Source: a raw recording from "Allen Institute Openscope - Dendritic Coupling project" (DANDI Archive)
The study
Awake head-fixed mice, free to run on a wheel, watch Gabor-patch sequences or natural movies whose learned patterns are sometimes violated, while two depths of a visual cortical area are imaged together. It asks whether coupling between apical dendrites and cell bodies depends on how well visual input matches predictions.

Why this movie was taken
It is one of many recordings in the collection, not chosen for what it shows. Male mouse 631188 (Rbp4-Cre;Camk2a-tTA;Ai93, 152 days old), posteromedial visual area, GCaMP6f in layer 5 pyramidal neurons (brighter when calcium rises with activity). Left: nominal depth 20 µm, aimed at apical dendrites. Right: 295 µm, aimed at cell bodies. Bright cells can ghost at the same spot in the other panel. Two-photon, 9.5 Hz, 3 raw frames averaged per frame, 160 frames, 0 to 50.12 s; excerpt of a longer session. Motion-corrected and denoised by the authors; contrast fixed separately per panel, gamma 0.7. No scale recorded. Gabor sequences ('rotate' block) run throughout: four 0.3 s images then 0.3 s blank, every 1.5 s. Surprise sequences: 7.9–13.6 s and 33.4–39.1 s. Mean running speed is 0 cm/s throughout.

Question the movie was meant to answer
How does activity in each plane behave during regular and surprise sequences, and is it related between the planes?

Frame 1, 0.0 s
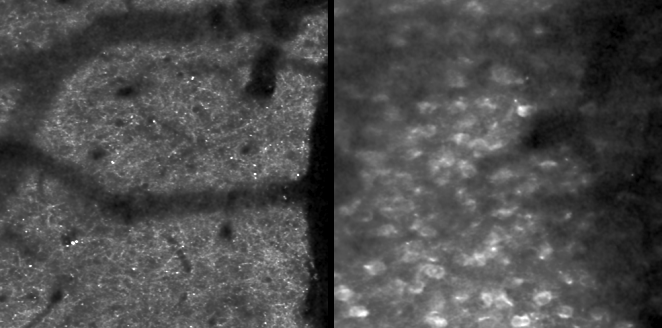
Layer 5 pyramidal neurons span the depth of the cortex: a cell body in the deep plane sends an apical dendrite up to branch into a tuft just under the pia. Tufts are known from other work to collect much long-range feedback, while basal and perisomatic dendrites take more feedforward and local input. Tuft calcium spikes can promote somatic bursts, and back-propagating action potentials can invade the tuft, so the coupling runs both ways. The experiment asks whether breaking a learned Gabor sequence changes activity in either compartment, or their coupling.

In the shallow plane, GCaMP6f fills a dense felt of fine, crossing processes, most likely tuft branches, with some axons possible. Bright dots may be dendrites in cross-section, spines or boutons, or autofluorescent granules; persistence will help separate them. Broad unlabelled channels are superficial blood vessels, and small dark holes are probably unlabelled cell bodies or capillaries. In the deep plane, many somata appear as rings because GCaMP6f is largely kept out of the nucleus.

The mouse is stationary and regular sequences are running. A few somata outshine their neighbours, but one frame cannot distinguish firing from high expression, and no branch here can be traced to its soma.

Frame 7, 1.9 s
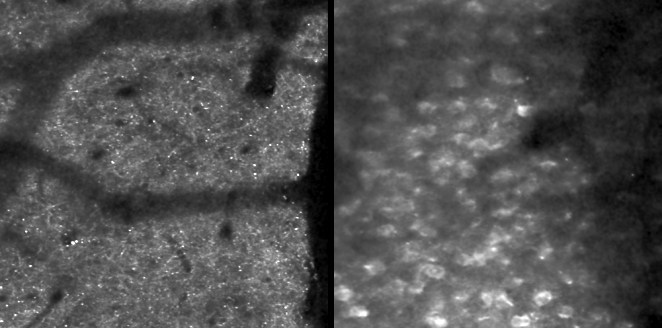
Over slightly more than one full Gabor cycle, the layer 5 somata stay largely quiet until the last frame. The brightest deep-plane cells, including the one beside the dark vessel and the sharply ringed ones, change by little more than a tenth. GCaMP6f signals from brief firing usually decay within several hundred milliseconds, so this steadiness favours high expression or raised resting calcium, though sustained firing is not excluded. Sparse or single spikes could also be lost in the averaging and out-of-focus neuropil glow.

At 1.9 s activity starts in both planes. Dozens of small sites brighten across the tuft felt and almost none dims, which a focus shift would not produce; calcium entry into many dendritic or axonal segments fits better. In the same frame a few deep profiles low in the labelled field begin to rise, including one ringed soma. One frame cannot show how far this goes. The bright cluster beside a small dark hole persists, so it probably reflects dense label or autofluorescence rather than brief activity.

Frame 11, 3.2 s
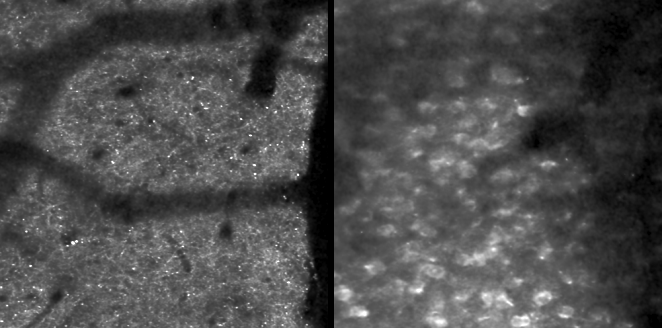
The layer 5 network is active in both planes together. One soma in the middle of the labelled field brightens at 2.2 s, has mostly faded by 2.5 s and is back near baseline by 2.8 s. A second, just below the dark vessel, rises at 2.5 s, peaks around 2.8 s and is fading at 3.2 s, while a small spot nearby and a few cells low in the field also rise. These staggered rises and decays are what GCaMP6f would give for short spike bursts.

The tuft felt joins in: more than a hundred small sites brighten at 2.2–2.5 s, very few dim, and many have faded by 3.2 s. Such one-sided brightening is not a focus shift, and because the shallow sites mostly lie away from the active somata, they are not ghosts. Shared input or a passing change in network state could raise calcium in tufts, axons and somata alike; back-propagating spikes could contribute, but no branch is matched to a soma.

If the surprise block starts on a sequence onset, counting back in 1.5 s steps places this interval across one regular sequence. The activity could be an image response, but spontaneous firing is equally possible until it repeats at the same phase.

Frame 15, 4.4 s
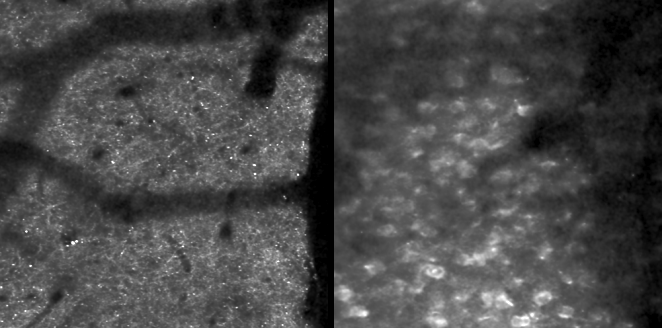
Two neighbouring layer 5 neurons fire together here, probably each in a short spike burst. A ringed soma low in the labelled field and a cell at the near end of the adjacent cluster both brighten sharply at 3.8 s. The clustered cell has lost most of its signal by 4.4 s, while the ringed cell stays strong at 4.1 s and remains clearly raised. Fast rise and slower fall fit GCaMP6f, and the longer signal could mean more spikes. A small spot toward the vessel side follows the same course. Most other somata hold steady, so somatic recruitment is sparse; shared input or chance timing could explain the pair.

By the assumed timing, the rise falls soon after sequence onset, possibly an image response. Yet the cell below the vessel, which had largely faded by 3.5 s, does not fire again at its expected phase near 4.1–4.4 s, so reliable locking is not supported for it.

The tuft felt brightens with them: scores of scattered sites are raised at 3.8–4.1 s and most have faded by 4.4 s, with almost none dimming. The planes therefore share this moment of activity, although nothing shows that the lit branches belong to the two firing cells.

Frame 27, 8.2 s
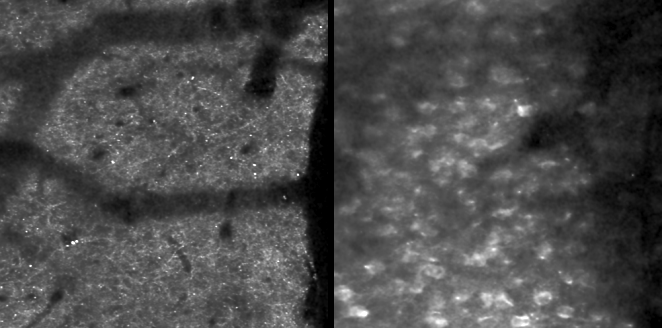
The layer 5 neuron beside the dark vessel recovers brightness that it had lost. It is dimmest around 4.4–5.0 s, roughly a third below its level at 0.6 s, then climbs to 8.2 s and nearly regains that level. The small spot beside it brightens too, and the surrounding upper part of the deep plane rises more weakly. Because GCaMP6f decays within several hundred milliseconds of brief firing, a climb lasting seconds would need sustained or repeated spiking, so expression alone does not explain this cell's brightness. The shared regional rise means that neuropil activity or a slow focus change near the vessel could contribute. The climb starts before the surprise block at 7.9 s, so the surprise did not trigger it.

The ringed soma falls back toward baseline by about 6 s. It is quiet at 6.9 s, about two cycles after its 3.8 s onset, which argues against reliable sequence locking.

A smaller event touches both planes at 5.4 s, when scattered tuft sites and a few deep spots brighten briefly; otherwise the tuft felt is quiet. Only about 0.3 s of surprise has elapsed, too little to judge a response.

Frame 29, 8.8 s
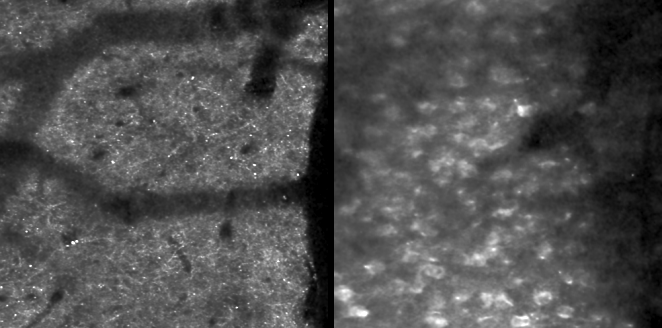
Calcium signal rises together in both planes as the surprise block opens. Between 8.2 and 8.8 s the tuft felt and the deep labelled tissue each brighten by nearly a tenth, and many small tuft sites and a smaller number of deep profiles stand out, with hardly any dimming. The neuron beside the dark vessel peaks with them. In the deep plane the rise is strongest in the upper part of the field, while the ringed soma that fired at 3.8 s hardly takes part.

One-sided brightening at many sites fits network-wide calcium entry better than a focus shift. Part of the glow spreads over an unlabelled vessel, however, so scattered and out-of-focus light must add to it. The fine process that stood out at 8.2 s is harder to separate from this brighter background.

This is probably not a response to a violation. In related Gabor experiments the unexpected image replaces the fourth one [PMC10860604]; if that holds here and the block starts on a sequence onset, it would only be appearing at about 8.8 s, when the rise is already at its peak. A shared fluctuation in network state, or a response to the earlier images, fits the timing better.

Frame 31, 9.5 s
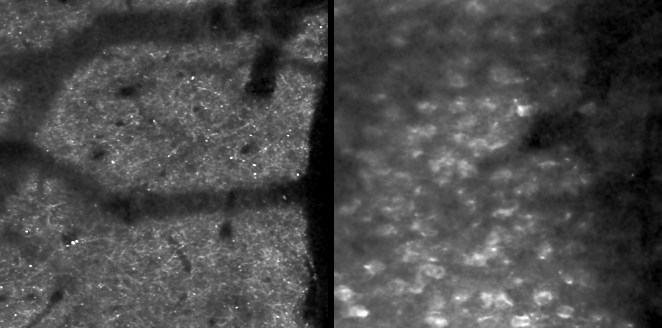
The shared calcium rise subsides in both planes as the first violated image would be shown. Tuft sites that stood out at 8.8 s fade through 9.1 s, and most are back near baseline by 9.5 s. The deep tissue and the neuron beside the dark vessel fall over the same frames. Because both planes decline together and in register, the softer puncta at 9.5 s reflect decaying calcium signal more than refocusing of the shallow plane.

If the assumed timing holds, the unexpected fourth image ran from about 8.8 to 9.1 s, followed by the blank. A strong burst to it should have raised somatic GCaMP6f by 9.1 or 9.5 s, yet no soma brightens newly, and the ringed and clustered cells low in the field stay near baseline. The larger event had begun before this image and simply continues to decay.

One presentation can rule out only a large, widespread response, and a weak one could hide beneath the falling signal. Weak, sparse or suppressive effects would need averaging across repeats.

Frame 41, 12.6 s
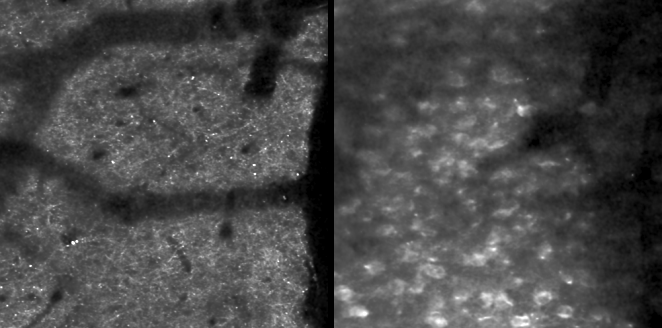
Through the rest of the surprise block, activity is mostly local in each plane. An oblique, beaded process in the shallow plane brightens along its length at 10.7 s, is weaker at 11.0 s and has faded by 11.7 s. Brightening strung along one process suggests calcium entry along a single dendritic branch or axon. By the assumed timing it follows the second unexpected image (about 10.3–10.6 s), so a surprise response is possible, but the first violation drew no such flash. A tight cluster beside a small dark hole, elsewhere in the felt, also flashes at 10.4 s. A faint matching glow in the deep plane under the beaded process is probably a ghost, and no soma clearly fires with it.

Scattered tuft sites brighten again at 11.7 s, just before or as the third unexpected image appears, with little in the deep plane. Then the end of a curved, labelled cell or process bordering the dark vessel brightens at 12.0 s and is near baseline by 12.6 s, probably a short burst. The same site did not light up with the first two unexpected images, so chance firing is as likely. The neuron beside the vessel dims gradually over the interval. These local events are not clearly paired between planes.

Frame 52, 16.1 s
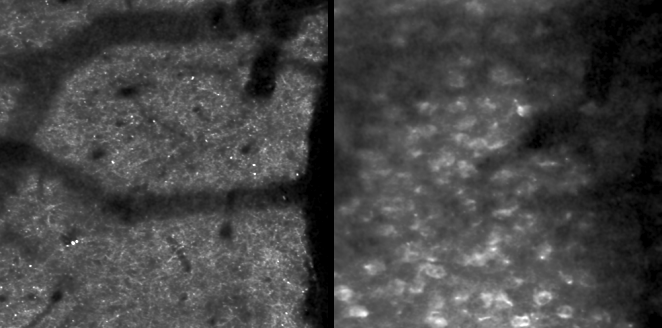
Soon after regular sequences resume, both planes are active together at 14.5 s. In the deep plane, a small spot at the far end of the labelled cluster, away from the ringed soma, brightens sharply at 14.5 s, is much weaker by 14.8 s and is near baseline by 15.4 s. This fits a short spike burst, although the spot may be only part of a soma or a thick dendrite. A few other somata rise weakly with it.

Among the tufts, several dozen scattered sites brighten in the same frame and almost none dims. The most conspicuous punctum persists at 14.8 s and is gone by 15.4 s. Most lie well away from the active deep spots, which argues against ghosting. The timing suggests shared network activity, but it gives no evidence that any lit branch belongs to a firing cell. The cluster beside the small dark hole, which flashed at 10.4 s, flashes again at 15.1 s.

By the assumed timing, 14.5 s falls about 0.6 s into the first regular sequence, after the last violation, which itself drew no visible recruitment. The neuron beside the vessel remains bright but continues to dim.

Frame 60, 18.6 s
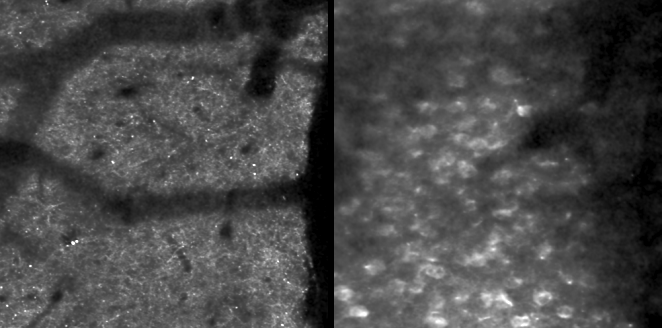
Both compartments stay quiet while regular sequences continue. By the assumed timing, a complete sequence runs from about 16.9 to 18.4 s, yet no layer 5 soma shows a clear rise and decay, including the ringed soma and the clustered cells that fired earlier. Expected images therefore do not reliably recruit these cells.

The neuron beside the dark vessel is still brighter than its neighbours, and a faint process running from it, probably a dendrite, stays visible. Its signal is not a plateau, however: by about 16 s it has lost roughly 30% of its 8.8 s level, and it recovers only slightly by 18.6 s. Such waxing and waning over seconds, partly shared with nearby tissue, suggests varying activity on top of strong expression or raised resting calcium; slow focus change remains possible.

The tuft felt shows no surge. Some puncta are softer by 18.6 s, but scattered loss of sharpness could be slight defocus. Neither plane provides a clear event to match.

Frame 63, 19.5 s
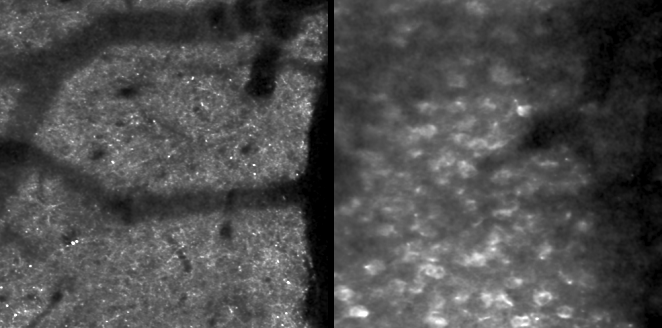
After a quiet start, many layer 5 processes and somata become active together at 19.5 s. In the deep plane several somata brighten in that frame, including one low at the field's edge and others among the upper rows, and the ringed soma rises modestly. In the tuft felt about a hundred small sites brighten at once while very few dim, a contrast of sign that a focus shift would not give. The rise is uneven from site to site, so a uniform change in illumination does not explain it either.

The active shallow sites mostly lie away from the active deep ones, so this is not ghosting. Common input or a shared network state could drive both, with tuft-to-soma or back-propagating signals as possible contributors, but single frames of about 0.3 s cannot order the compartments.

By the assumed timing it falls during the fourth image of a regular sequence, whereas the 3.8 s event came early in a sequence and the 14.5 s event in the middle, so it gives no support for locking to one image. No violation is under way, so surprise is not required. The neuron beside the dark vessel brightens only slightly.

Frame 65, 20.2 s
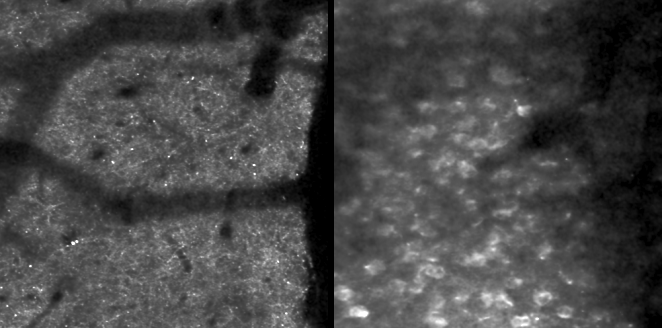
The shared calcium event of 19.5 s runs its course over the next two frames. One soma low at the field's edge is brightest at 19.9 s and clearly dimmer by 20.2 s, and another small soma higher up follows the same course, as GCaMP6f would after short bursts. The ringed soma, which rose only slightly, is already back near baseline at 19.9 s. The two cells that fired together at 3.8 s are therefore not the main participants this time.

The tuft felt decays with them: most sites that lit up at 19.5 s have faded by 20.2 s. Rise and decay within about 0.7 s in both planes fit brief calcium entry and argue against a lasting focus change. The coincidence links the planes at the level of the population, but no soma is matched to its own tuft.

By the assumed timing, this interval spans the blank and the first image of the next regular sequence. The decay continues across that onset, which draws no separate visible response, though one starting late in the image would not yet have developed. The neuron beside the dark vessel dims slightly.

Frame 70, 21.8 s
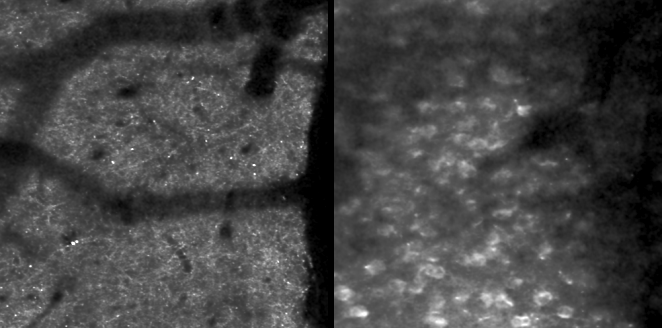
A short stretch of one shallow process takes up calcium here, part of a smaller flare of activity. A tight cluster of puncta beside the narrow oblique vessel, on the far side of the broad vessel, is already faintly raised at 20.2 s. It peaks at 20.5 s, fades through 20.8 and 21.1 s, and is nearly gone by 21.4 s. This fast rise and slower fall fits GCaMP6f reporting activity better than a focus shift. The same site flashed at 10.4 and 15.1 s, so it is a repeatedly active process. Those earlier flashes came late in their sequences and this one near the third image, so no single image explains them.

Other scattered tuft sites also brighten at 20.5 s, and a few deep profiles rise weakly, but no soma fires strongly and the matching deep spot stays dark, so ghosting is unlikely. In primary visual cortex, calcium events confined to one layer 5 tuft branch are rare and small [PMC6974354], so a spine cluster or an axon with several boutons is as plausible as a locally active tuft branch; a wider tuft event crossing the plane only here is also possible.

At 21.8 s another oblique process looks clearer, but one frame cannot establish activity.

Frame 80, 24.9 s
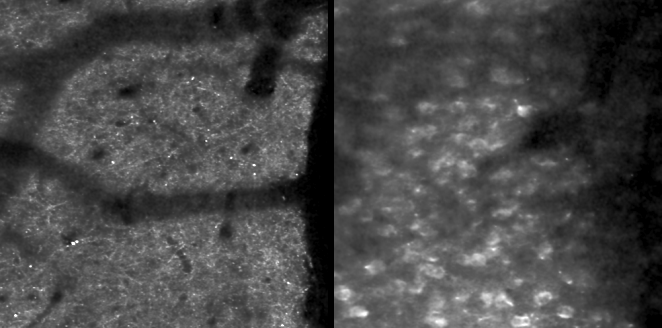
One layer 5 neuron low in the labelled field probably fires a short burst while the rest of the population stays quiet. Its soma, beside a sharply ringed neighbour, begins to rise by 23.6 s, stands out at 24.0 s and fades through 24.3 s to its earlier level by 24.9 s. The neighbouring ring does not follow, so a calcium rise in this cell fits better than a shift in focus. By the assumed timing, the rise falls around the third or fourth image of a regular sequence, but it has no clear counterpart one cycle earlier, so locking to an image is unsupported. The neuron beside the dark vessel stays bright, below the peak it reached at 8.8 s.

The tuft felt shows no matching surge. Radiating processes beyond the broad vessel look clearest around 22.7 s and softer later, and some puncta differ by 24.9 s; weak local calcium signals or slight refocusing could explain both. A single soma can therefore fire without visible change in the tuft felt, as expected if one cell's branches are too few or too dim to see.

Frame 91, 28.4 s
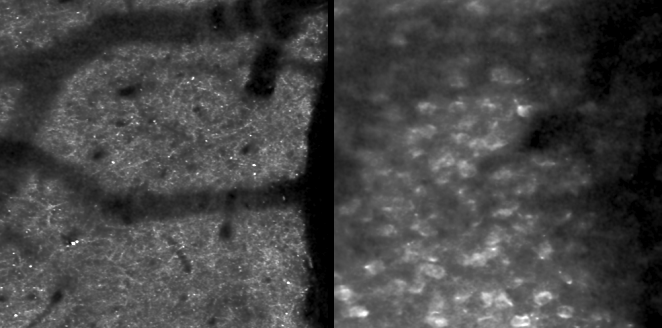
Two brief episodes each involve both planes. At 25.2–25.5 s calcium rises at the hub of the radiating processes beyond the broad vessel and along its arms, then has largely faded by 26.2 s. This is probably real activity at a dendritic branch point, though a branching axon remains possible. Several separate tuft sites light up with it, including a short process and two puncta on the other side of the broad vessel. In the deep plane several small profiles and the neuron beside the dark vessel brighten at 25.2 s.

At 26.2 s the layer 5 soma at the end of the upper row farthest from the dark vessel is bright, after a first rise at 25.8 s; it is much dimmer at 26.5 s and near baseline by 27.1 s, as after a short spike burst. Several shallow puncta brighten in the same frame at other places. By the assumed timing it fires around the first or second image, but it stays quiet one cycle later at 27.7 s, so locking is unsupported. A cell at the near end of the cluster, one of the pair that fired at 3.8 s, rises at 27.4 s.

The active sites in the two planes are laterally separate, which argues against ghosting, but no visible process joins them. Their order cannot show that tuft activity drove the burst.

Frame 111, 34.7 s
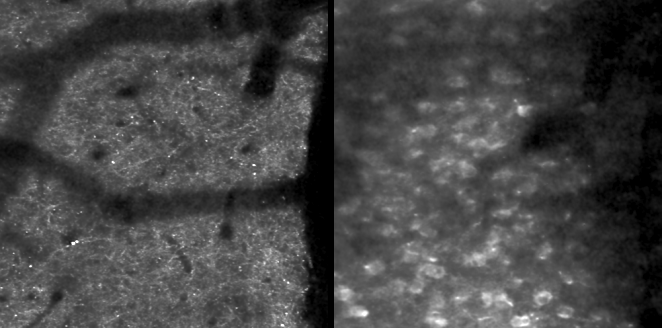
Through the last regular sequences and into the second surprise block, activity is sparse but occasionally touches both planes. At 30.9 s a layer 5 soma near the lower edge of the deep plane brightens and is fading by 31.2 s, as after a short burst. In the same frames a short tuft-layer process on the far side of the broad vessel and the repeatedly active cluster beside the small dark hole also rise. A small deep spot near the middle of the labelled field stands out at 31.5 s and is weaker by 32.5 s, probably activity in a dendritic segment or the edge of a soma.

At 32.5 s a different short cluster brightens, beside the short, isolated oblique vessel segment well away from the dark-hole site. It holds at 32.8 s, weakens by 33.1 s and is gone by 33.7 s, while the dark-hole site stays quiet. These are therefore two separate processes, and their timing should not be pooled as a preference for one image. The deep plane shows no partner for this flash.

An oblique process nearer the broad upper vessels is clearer at 34.7 s, which could be activity or focus. The neuron beside the dark vessel stays bright. The first unexpected image would have only just ended, so the lack of recruitment is not yet informative.

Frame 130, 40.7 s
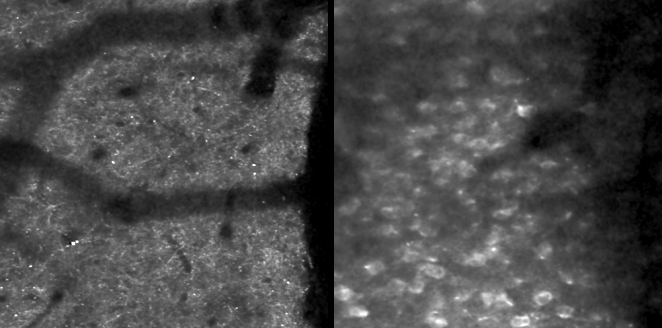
Layer 5 neurons fire at several points in the second surprise block, twice together with the tuft felt. At 35.6–35.9 s a soma toward the top of the field, the ringed cell at the lower edge and several smaller deep profiles brighten, along with scattered tuft sites. This begins before the second unexpected image (about 35.8 s), so it need not involve surprise.

A stronger shared event comes at 37.8–38.1 s. The soma in the upper row nearest the bright cell beside the dark vessel rises at 37.8 s, peaks at 38.1 s and is nearly back to baseline by 38.8 s. Other deep cells low in the field and about fifty tuft sites brighten with it, while few dim. By the assumed timing this follows the third unexpected image (37.3–37.6 s) but straddles the next sequence onset, and the same cell does not respond after the other violations. It also brightened weakly at 27.7 s in a regular sequence, so a surprise response is possible but unproven.

At 39.4 s the curved cell adjoining the ringed soma of the 3.8 s pair fires briefly, after the fourth violation and before any tuft surge. The oblique process clearer at 34.7 s remains visible, which favours stable label or focus over a brief calcium event.

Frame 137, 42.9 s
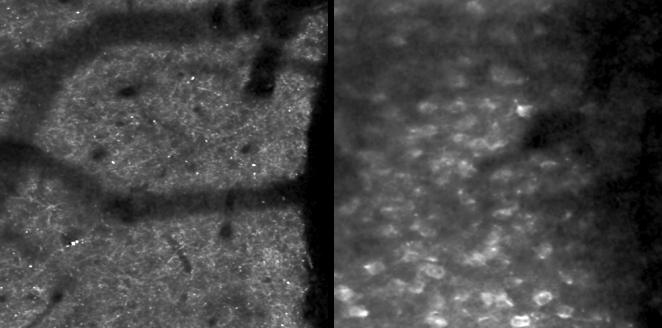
One layer 5 neuron at the lower edge of the deep plane fires strongly here, one of the clearest somatic events so far. Its ringed soma is near baseline through 41.6 s, intensely bright by 42.2 s, still bright at 42.6 s and fading at 42.9 s, when the dark nucleus shows again; at the peak the display probably saturates and masks it. This course fits a spike burst of perhaps several spikes. Neighbouring somata hold steady, so it is neither a focus change nor a population response.

By the assumed timing, the rise falls around the third or fourth image of a regular sequence, well after the surprise block. The cell was quiet at 40.7 s, one cycle before the peak, so reliable image locking is unsupported.

Among the tufts, a small spot near the radiating processes brightens at 41.3 s and weakens afterward, possibly local calcium entry. It lies far from the active soma, and no surge appears in the tufts during the burst, so no coupling is visible.

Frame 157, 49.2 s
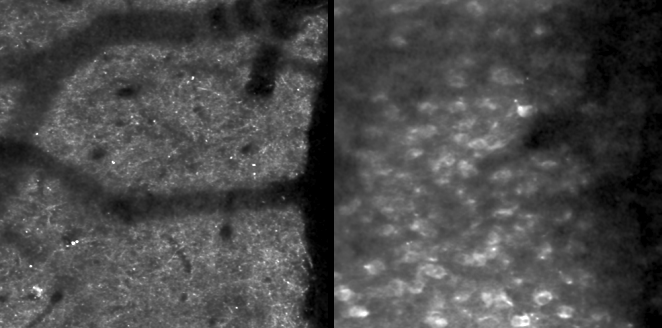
One patch of tuft-layer process flashes repeatedly here, and both planes share further bursts of activity. Beside the small dark hole at the end of a narrow oblique vessel, a tight cluster of puncta and short segments brightens at 43.2–43.5 s, most strongly at 44.4 s, again at 45.7–46.0 s, and at 49.2 s after several quiet seconds. Its surroundings are far steadier, so calcium entry into one tuft branch or bouton-bearing axon fits better than refocusing. By the assumed timing these flashes fall from about 0.3 to 1.1 s into their sequences, spread across all four images, so this is irregular bursting rather than a preference for one image. The matching deep spot carries only a faint ghost.

At 44.4 s the flash belongs to a wider event: dozens of other tuft sites brighten, and several layer 5 somata in the middle of the deep plane rise together, one of them peaking at 44.8 s. At 46.7 s a soma high in the field fires strongly while the tuft felt is quiet. At 49.2 s scattered tuft sites and several somata low in the field brighten along with the patch.

The neuron beside the dark vessel also shows a brief rise at 43.5 s, a sign that this unusually bright cell is active. Activity is thus sometimes shared between planes, but no branch is matched to its own soma.

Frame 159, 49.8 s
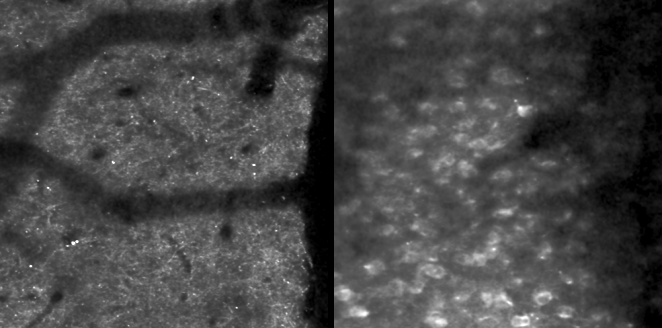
The active patch of tuft-layer process now clears its calcium. The cluster beside the small dark hole is still nearly at its peak at 49.5 s and almost back to baseline by 49.8 s, while nearby fixed puncta keep their brightness. A fall this quick fits GCaMP6f after brief local calcium entry and argues against refocusing, though a tuft branch and a bouton-bearing axon still look alike. By the assumed timing, the fall runs from the third image into the blank.

The patch does not act alone. Several somata low in the deep plane, raised slightly at 49.2 s, fade over the same frames, as do scattered tuft sites, and the neuron beside the dark vessel dims a little. No strong somatic burst follows.

Across the movie, many events are local and unpaired, but the larger ones, such as those at 2.2, 8.8, 19.5, 38.1 and 44.4 s, involve both planes in the same frames during regular and surprise sequences alike. That is shared population activity. It does not show that one neuron's tuft and soma are coupled, nor that surprise changes the link; this would take matched dendrite–soma pairs and many repeats.

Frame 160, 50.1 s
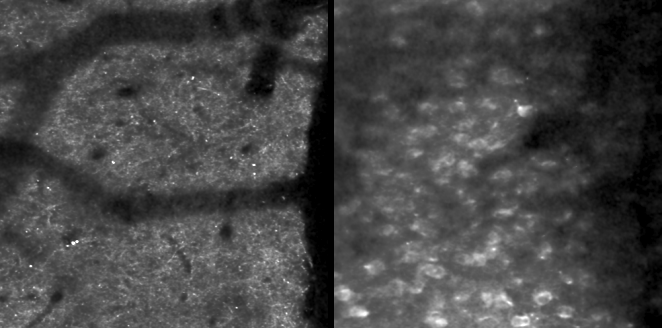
Neither compartment visibly changes in this last step. The layer 5 somata keep their brightness to within frame-to-frame flicker, including the ringed cells. The neuron beside the dark vessel is still among the brightest cells at the end of the movie, although its signal has waxed and waned throughout. A slight dimming of one elongated soma below the vessel is too small to count as an event.

Among the tufts, the patch beside the small dark hole stays near baseline, so its latest calcium entry has ended and has not immediately recurred. The fixed bright puncta persist, as expected for dense label or autofluorescent granules.

By the assumed timing, a new regular sequence began at about 49.9 s. Only about 0.2 s has passed, and visual delay plus GCaMP6f's rise time would hide most of any response, so this quiet says little about the first image. With both planes inactive, it adds no evidence for or against coupling.

